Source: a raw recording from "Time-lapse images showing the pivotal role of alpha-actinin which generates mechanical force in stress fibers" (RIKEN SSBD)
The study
The authors compare C2C12 cells expressing an shRNA against all four alpha-actinin isoforms (knockdown) with cells expressing a non-targeting shRNA. The dataset holds confocal time-lapse of myosin IIA-GFP and LifeAct-mCherry, FRAP of GFP-actin on stress fibers, and phase-contrast migration movies on glass or 2.3 kPa polyacrylamide gel.

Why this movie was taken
It is one of several control recordings for the single-cell migration assay. Live cells with non-targeting shRNA were seeded sparsely on fibronectin-coated glass and grown overnight. Grey is phase contrast (Nikon BioStation IM, 37 C, 5% CO2), with no fluorescence, so no protein is labelled. Single panel; 25 frames, 10 min apart, 0 to 240 min; 0.441 µm per pixel, field 353 x 265 µm. No stimulus or drug is recorded. One focal plane of seven (2 µm apart) is shown throughout. Contrast is fixed, so bright halos can clip; there is no drift or background correction. Whole-field brightness changes are probably instrumental, and stationary blurred rings or shading are probably out-of-focus material or optics (both inferred).

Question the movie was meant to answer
How do control cells move and change shape on glass over 4 hours, as a reference for knockdown cells and for the soft gel?

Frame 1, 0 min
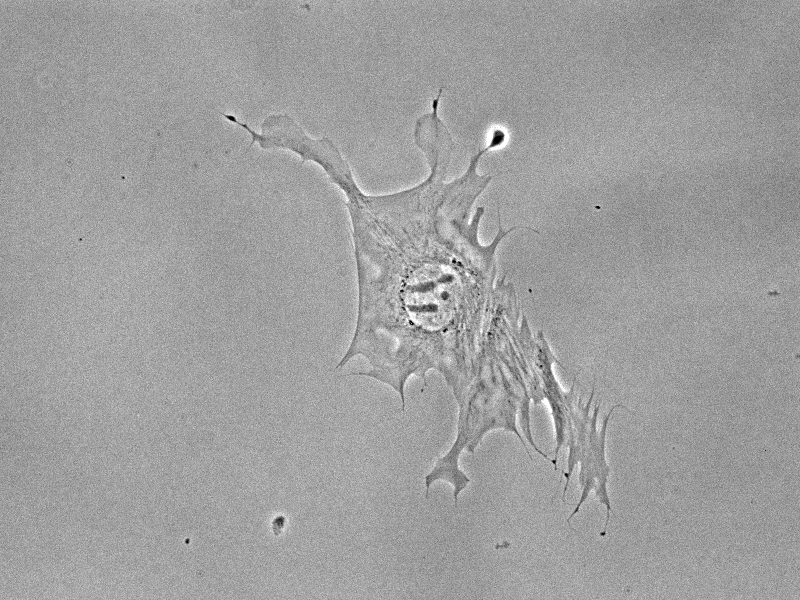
A single C2C12 myoblast, a proliferating muscle precursor, is anchored to fibronectin-coated glass and pulling on it from many sides. Such cells crawl when actin polymerisation pushes out lamellipodia, integrin adhesions grip the fibronectin, and myosin II contracts actin bundles until rear adhesions release. Alpha-actinin crosslinks those bundles and helps link them to adhesions. This control cell should retain it, so the movie will show how a cell with that machinery balances protrusion, grip and release on rigid glass.

The cell is in interphase and very well spread, reaching about 250 µm between its farthest tips. Its one intact nucleus holds three dense bodies, probably nucleoli, and is ringed by dark granules that may be lysosomes or lipid droplets. Smooth inward-curving edges between pointed tips indicate a cortex under tension between adhesions. Parallel striations beside the nucleus, running into the serrated flank, are probably stress fibers, though nothing here labels actin.

No single front dominates. A long arm with a thin, broad margin on one side could be protruding, while the spiky, tapered processes on the opposite flank resemble a retracting tail with retraction fibers. One still frame cannot establish direction, so polarity remains a guess.

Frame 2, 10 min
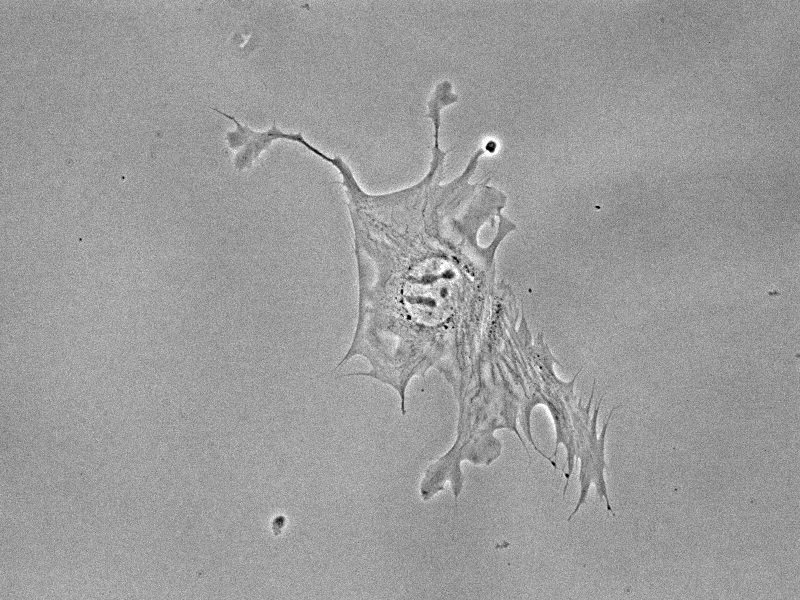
The cell is turning over its protrusions without committing to a direction: peripheral membrane reshapes within 10 minutes while the nucleus and central body barely shift. The long arm loses the thin margin along its shaft, which narrows to a dense cord, yet its far end keeps its reach and now carries a small fan. The neighbouring process likewise loses the sheet at its base and gains one at its tip. Lamellipodia therefore seem to be short-lived here, with new actin assembly probably starting where a tip still grips, while the shaft behind thins under tension.

Elsewhere, a lamella now fills much of the bay above the nucleus, where a finger and spike stood, and encloses a hole. The lower process has also gained rounded sheets.

On the serrated flank, only the farthest tip draws in, by roughly 10 µm, while the tip beside it and the oval gap within the flank stay nearly as they were. One adhesion there probably released. This barely favours the tail reading, and with protrusions on several sides, the cell still has no clear front.

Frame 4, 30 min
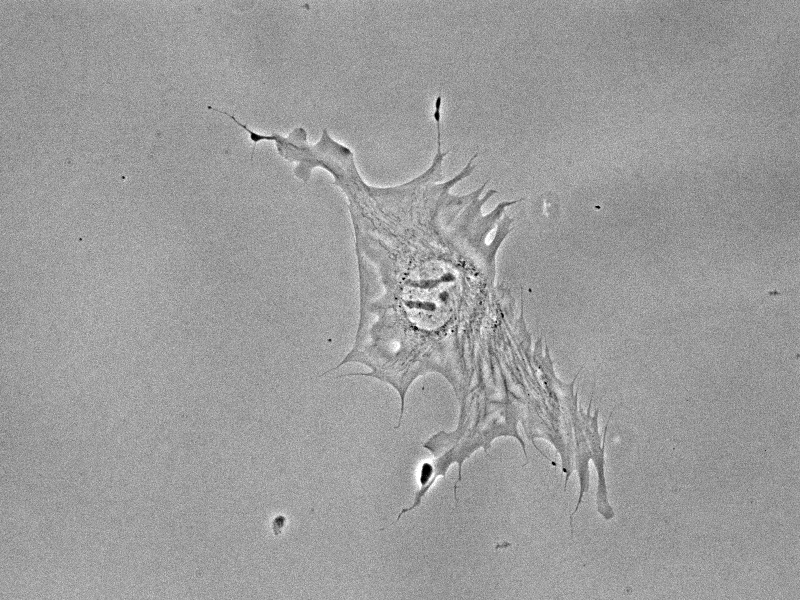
The cell is sending lamellipodia outward along its existing processes and then losing them at the tips, while the nucleus stays almost still. On the long arm, the terminal fan first collapses into a dense, haloed knob. A new sheet meanwhile opens at the arm's base, and its outer edge then spreads about 15 µm along the shaft in 10 minutes. This corrects my suggestion that assembly starts at the gripping tip: the earlier shift of membrane from shaft to tip may have been a similar wave. In neurons, such actin waves travel along neurites, but actin is unlabelled here.

The neighbouring process and the lower process also lose their fans, leaving dense, thick bodies on thin threads. The threads are probably retraction fibers still stuck to fibronectin. The bay lamella breaks into spikes, as if its edge were drawing back between adhesions.

On the serrated flank, membrane fills most of the gap and one tip forms a small paddle, which weakens the tail reading.

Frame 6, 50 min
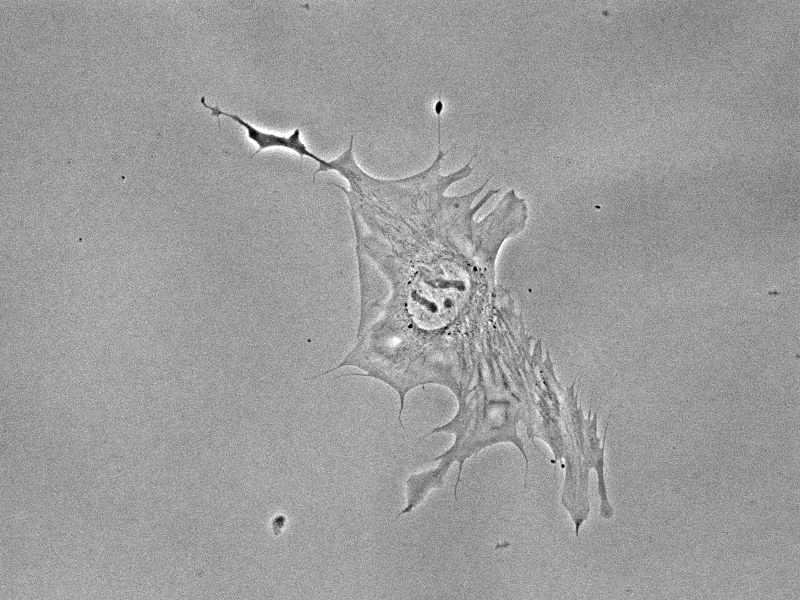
The cell repeats its cycle of outward-moving protrusions, and its nucleus turns within a body that barely travels. On the long arm, the sheet that opened near the base reaches the outer shaft by 40 min, leaving a thin cord behind. By 50 min that outer membrane has drawn into a dense, haloed body, while a small, spiky web opens at the base. This second round strengthens the wave idea, though each sheet may instead assemble afresh. The tip gains only about 5 µm.

The lower process's dense body flattens back into lamella, and a sheet then forms at its tip. Condensed membrane is therefore reusable, not necessarily the start of permanent retraction. The bay lamella closes its hole and broadens into a blunt paddle, and a serrated-flank lobe widens and advances, further weakening the tail reading.

The nucleoli rotate together by roughly 20–30°, while the nucleus shifts only a few micrometres. In other cells, dynein on microtubules or actin flow coupled through LINC complexes turns nuclei; either is possible here.

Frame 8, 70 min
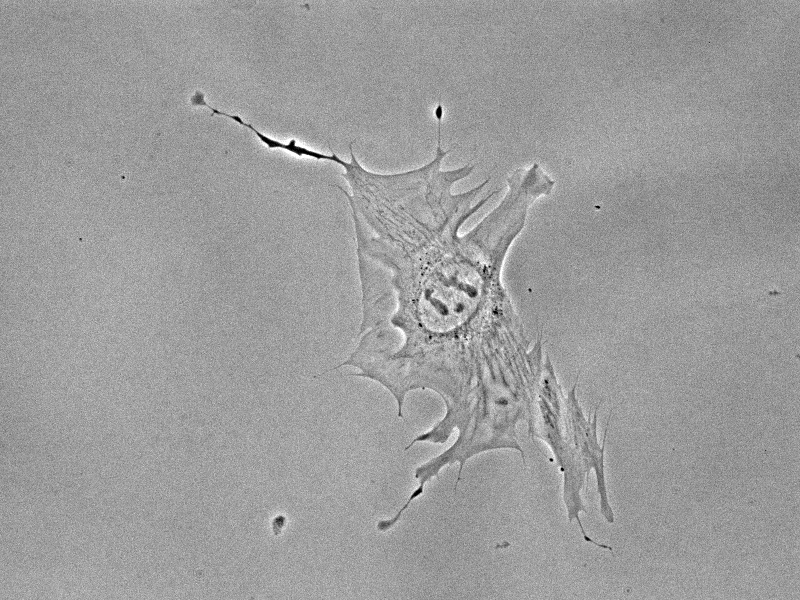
The cell is extending processes at several points, but its nucleus now shifts about 5 µm toward the paddle side. The blunt paddle advances roughly 15 µm and opens a small fan, while the slit beside it deepens toward the cell body. Across the nucleus from the paddle, a scalloped boundary sharpens within the lamella; thicker cytoplasm may be drawing inward from a sheet whose outer edge stays anchored. Together these hint at a weak bias toward the paddle. The nucleoli keep turning in the same direction, so the rotation is sustained.

On the long arm, the base web enlarges slightly by 60 min but collapses into the dense cord by 70 min instead of spreading outward. Protrusions there do not always travel, which weakens the wave idea.

The lower process condenses, then reaches about 10 µm farther as a thin thread ending in a small pad. The serrated-flank lobe broadens, then narrows to a kinked thread reaching past its earlier edge. Thinning here accompanies net extension, so these threads are not simply retraction fibers.

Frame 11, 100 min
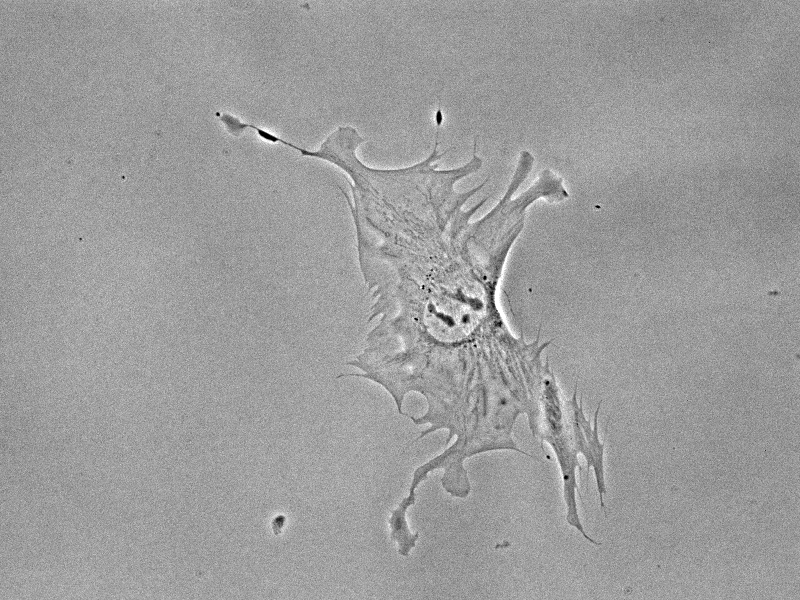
The cell pulls in its long arm while protruding from the lower process, and its nucleus drifts about 6 µm away from the paddle, so the paddle bias I suggested did not hold. Nuclear rotation has nearly stopped.

The lower process gives the clearest support yet for outward-travelling protrusion. Its shaft widens by 80 min and the sheet reaches the tip as a fan by 90 min. The fan then bends, so by 100 min its edge lies about 13 µm nearer the cell's lower end but only about 5 µm farther from the base, where a new lobe opens. A broad sheet beside this process spreads until 90 min, then breaks into spikes. By contrast, the long arm's tip retreats about 10 µm, probably because its adhesions slip or release, while new lamella spreads along its base.

Beside the nucleus, the concave flank peels inward after a small gap opens at 90 min, crowding granules against the nucleus. Failing adhesions under myosin tension could explain this. The opposite margin frays into spikes, and the paddle forks. Protrusion remains multipolar.

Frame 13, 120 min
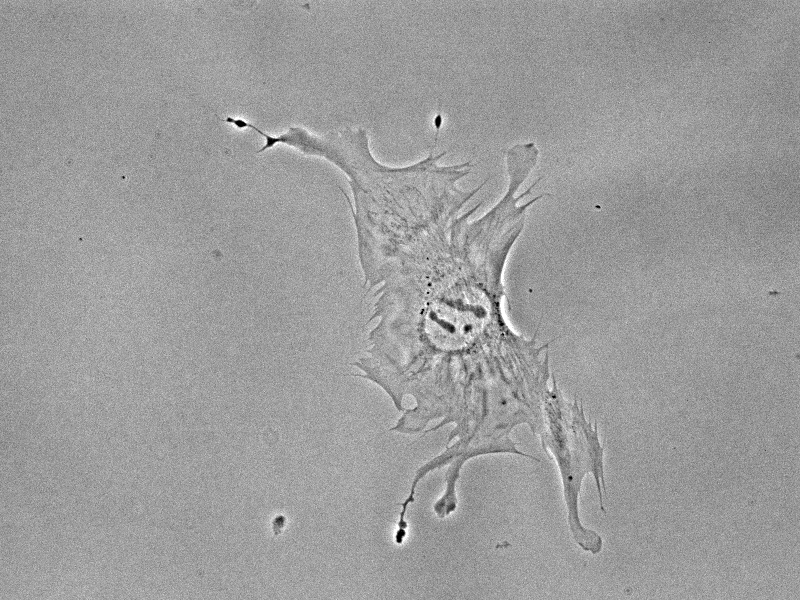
The cell is redistributing protrusion among its processes while its nucleus stays almost still and shows no clear further rotation. The long arm now shows the base-to-tip behaviour that failed at 70 min: the lamella at its base spreads about 15 µm outward along the shaft over 20 minutes, even as the terminal fan collapses and the tip draws back slightly. Outward travel is therefore recurrent but not reliable.

The lower process's fan condenses into a haloed body within 10 minutes, on a thread that becomes beaded but stays attached. Its basal lobe opens into a paddle, then shrinks to a stalk with a dense knob. Actin disassembly or myosin contraction could cause either collapse.

The forked paddle loses one fan, leaving spikes, while the other prong broadens; the two may compete for a limited protrusive machinery. On the serrated flank, the pointed tip rounds into a small fan. The concave flank beside the nucleus stops peeling, and part of its edge flattens again, so adhesion loss there looks local and reversible.

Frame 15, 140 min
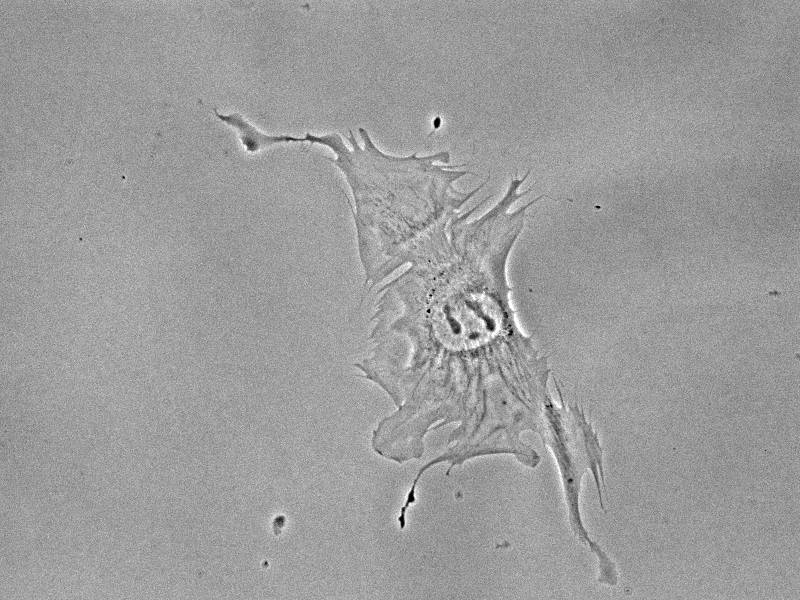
The cell switches its outgrowth to new sites, loses one tether, and its nucleus starts turning again. On the long arm, the basal lamella continues outward: a sheet opens near the tip by 130 min and spreads along the outer arm by 140 min, while the shaft behind thins to a cord. This is the clearest base-to-tip transfer on this arm.

The neighbouring process had been reduced to a dense body on a thread. That thread is pulled oblique at 130 min; by 140 min only a stub hangs from the body, so the thread has probably broken under tension and left the body on the fibronectin.

The paddle's surviving prong advances about 7 µm by 130 min, then collapses into spikes by 140 min, so winning the suggested competition did not stabilise it. The lower process's basal stalk shrinks to a ball and is lost, while rounded lamellae grow on both sides of it. The serrated flank's fan reaches about 15–18 µm farther on a narrowing shaft.

The nucleoli turn together about 30°, mostly after 130 min, as the nucleus shifts about 5 µm toward the concave flank. A slit opens across the opposite margin, perhaps where tension separates weakly attached lamella.

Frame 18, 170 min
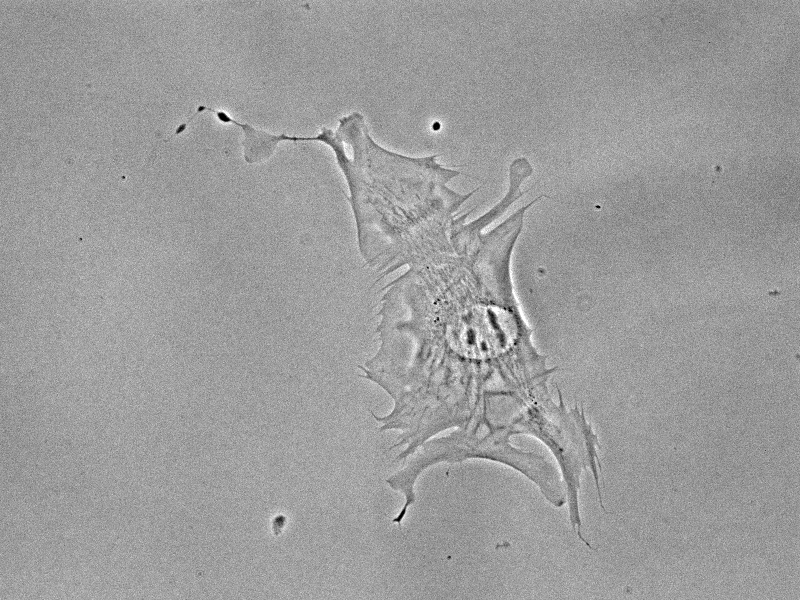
The cell again trades protrusions between sites, and its nucleus drifts about 7 µm toward the concave and serrated flanks. The nucleoli turn roughly another 20°, mostly by 150 min, then largely stop.

The serrated flank's fan collapses to a knob within 10 minutes and its tip draws back about 18 µm, erasing its earlier gain. That fan probably never built adhesions strong enough to resist tension. The lobe between this flank and the lower process instead advances steadily by about 20 µm, while its partner on the far side of that process breaks into spikes. The collapsed paddle regrows as a club, so collapse leaves a site reusable.

On the long arm, the outer sheet condenses into beads while a new basal lamella forms and travels outward, leaving a thin cord: another base-to-tip round. Beyond the beads, a thread reaches about 30 µm farther by 160 min, then fades partly back. Filopodium-like actin or microtubules could drive it.

The body left by the neighbouring process has no visible thread from 150 min. It stops moving toward the cell and rounds from a spindle, as expected once a tether's pull is gone.

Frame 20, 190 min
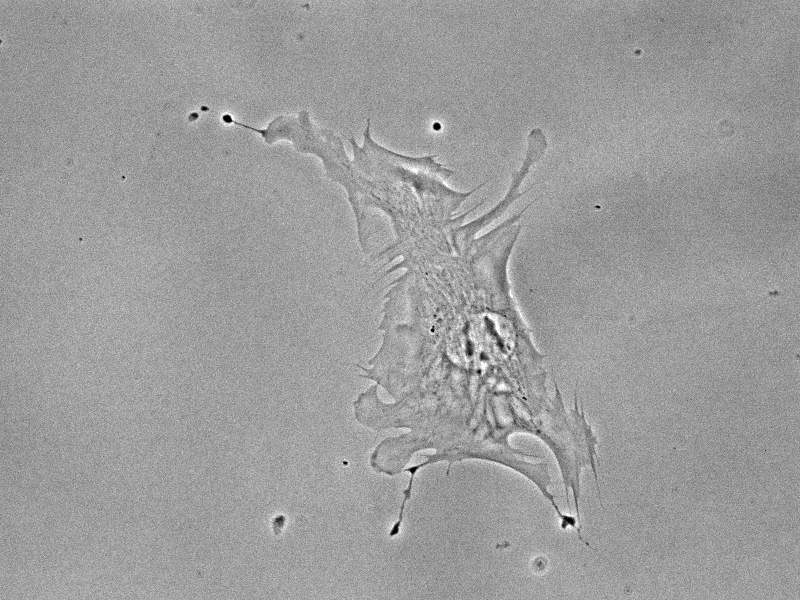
The cell grows from several corners while its older processes collapse, and its nucleus drifts only about 4 µm toward its lower end without clear rotation. The regrown club is the most persistent protrusion now: it lengthens about 15 µm over 20 minutes, keeping a small fan at its tip.

On the long arm, the outer sheet condenses into a bead by 180 min as another basal lamella forms, and that lamella spreads outward by 190 min. This round repeats the base-to-tip pattern. The lower process does the same: its basal sheet gives way by 180 min to a paddle near the tip on a thinned shaft, which condenses by 190 min. The long arm's farthest beads draw together, and no link to the arm is resolved; the cell may be shedding them, or the thread may be too thin to see.

The lobe beside the lower process advances until 180 min, then collapses into a haloed body on a thread, so its steady advance did not make it stable. Meanwhile the spiky margin on the other side of that process fills into two rounded lamellae. Actin assembly probably restarts between retained adhesions there. A bright slit appears in the lamella between the long arm and club, suggesting local tearing or a raised fold under tension.

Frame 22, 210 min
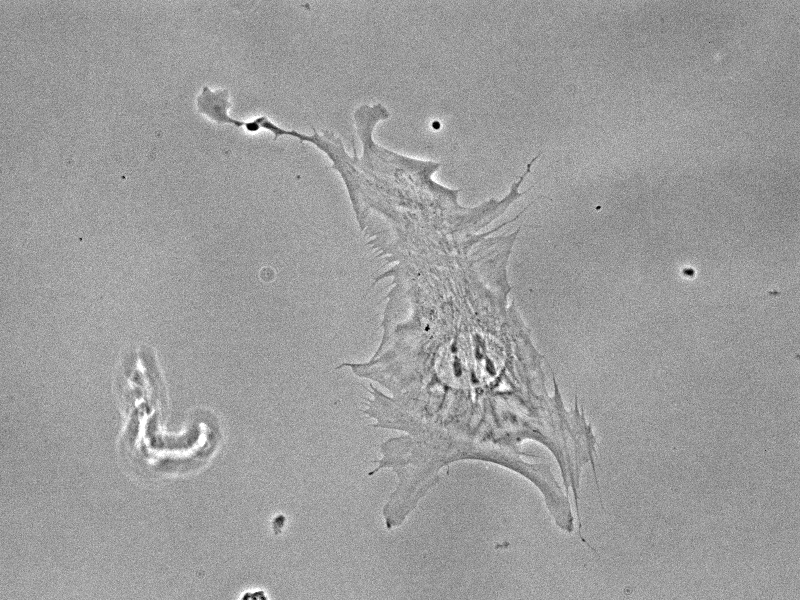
The cell re-spreads along threads it had left behind, so its collapsed processes were still gripping the fibronectin. Lamella from the long arm's base reaches the stranded beads by 200 min. By 210 min a fan caps the tip and the shaft has thinned around a dense body. The arm evidently reoccupied the beads, which makes my suggestion that it was shedding them less likely.

The lobe beside the lower process refills its thread by 200 min, and the lower process does so by 210 min, both nearly to their old tips. Those tips probably keep integrin adhesions, so new membrane and actin need only follow an anchored track.

In exchange, the club shrinks to a beaded thread about 10 µm shorter, and the two rounded lamellae fray into spikes. A spike beside the long arm broadens into a fan-tipped stalk.

The nucleus moves about 10 µm toward the lower end, mostly after 200 min, with little rotation. This continues its previous drift and hints at a lower-end bias.

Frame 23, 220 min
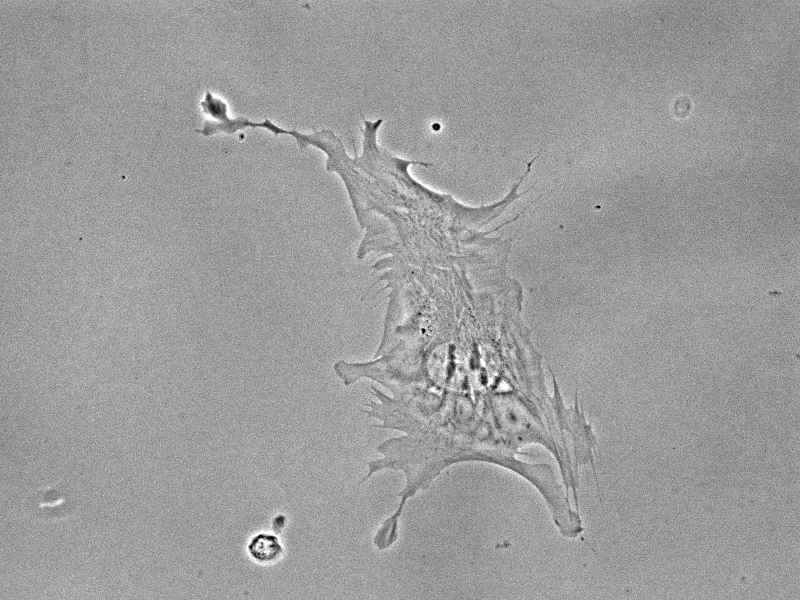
The cell keeps its outermost anchorage while rebuilding the membrane between tips, and its nucleus moves only a few micrometres with little rotation, so the lower-end bias stays weak. Of the two processes at the lower end, the one beside the frayed lamellae reaches about 10 µm farther while its shaft collapses to a thread behind a paddle. Its broader neighbour holds its place. As before, thinning accompanies extension, probably because lamellar membrane and actin shift toward a newly gripping tip.

On the long arm, the terminal fan condenses into a dense, haloed body as the shaft's dense body gives way to a flat sheet near the tip. The tip barely retreats, so contraction there does not require adhesion release.

The concave flank is no longer concave throughout: a thin, folded lamella bulges a few micrometres outward near where the edge once peeled. On the opposite margin, a spike fills into a blunt, fan-tipped club with almost no added reach, supporting regrowth along an anchored track. The stalk beside the long arm loses its fan to spikes, and the adjoining bay edge smooths into a taut curve, consistent with cortical tension between adhesions.

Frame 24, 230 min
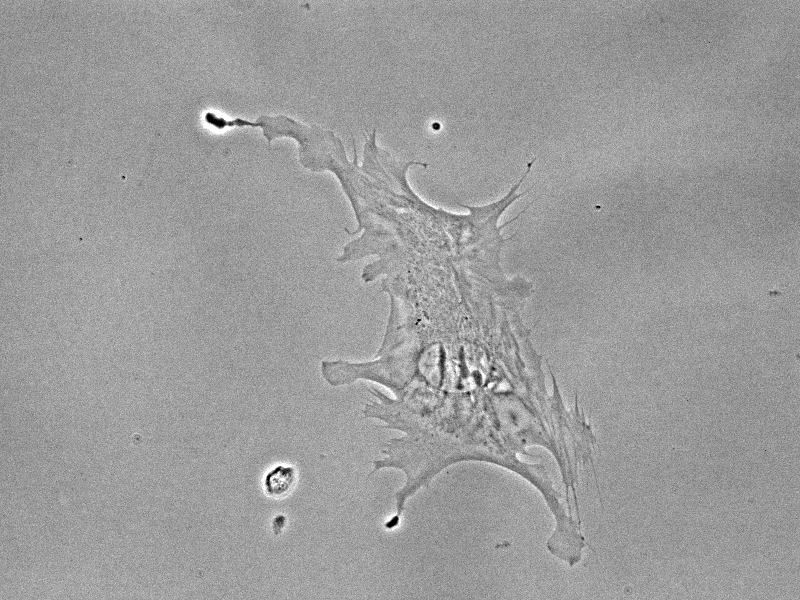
The cell starts another base-to-tip round on its long arm, and its nucleus shifts about 4–5 µm away from the concave flank, toward the margin bearing the club, with little rotation, so the lower-end bias does not continue. The arm's basal lamella spreads about 15 µm outward, while the terminal body loses its side branch and rounds into a denser knob on a short thread. Actin assembly near the base and contraction or disassembly at the tip could run in parallel.

The two lower processes swap behaviour: the recently extended one condenses its paddle and retreats about 10 µm, erasing its gain, while its broader neighbour opens a fan and advances about 12 µm. Thinning with extension there was therefore not a sign of lasting grip.

The club now reaches about 6 µm farther, beyond simple regrowth along its track. Spikes between it and the arm fill into small lobes. On the concave flank, the bulging lamella draws into one lobe that protrudes slightly farther. The bay edge beside the long arm draws inward from its retained hook-like tip, as expected if cortical tension pulls between anchored points.

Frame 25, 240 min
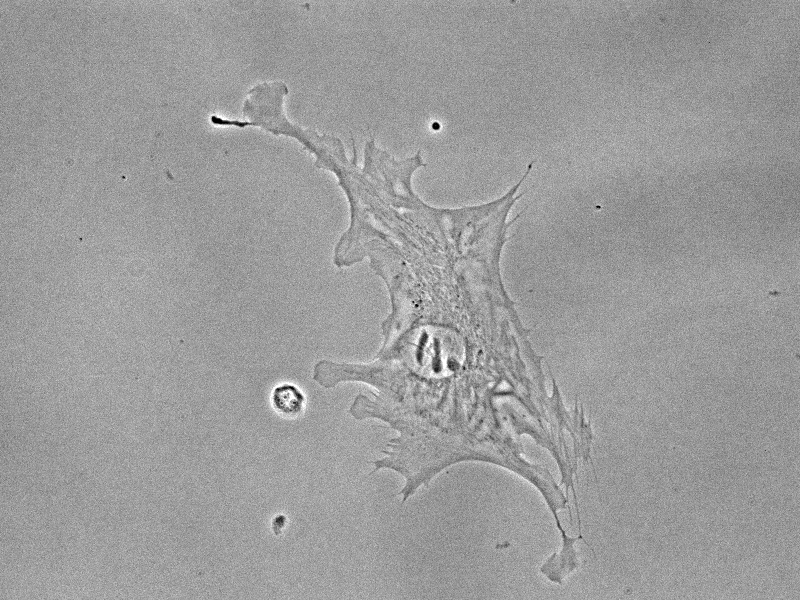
The cell moves its nucleus about 12 µm toward the margin bearing the club and toward the long arm, with only about 10° of turning. The shift away from the concave flank continues from the last interval; the component toward the long arm is new and reverses the earlier drift toward the lower end. The nucleus also looks rounder, while the triangular gap beside it stays put and the striations behind it sharpen. This suggests that actomyosin or microtubule forces shift the nucleus through a largely stationary cell body.

The long arm completes its base-to-tip round: the lamella opens as a fan near the tip, its shaft thins, and the terminal knob stretches into a rod without losing reach.

The two lower processes diverge further. The one that was condensing loses its dense body and ends about 13 µm shorter, so its grip failed; whether the body was reabsorbed or shed is unclear. Its neighbour advances about 10 µm on a thread-thin shaft.

Spikes below the club fill into a lobe, while the concave flank's own lobe withdraws about 12 µm and leaves a taut inward curve. After 4 hours, this control cell is still multipolar, remodelling its edge constantly without a stable front.

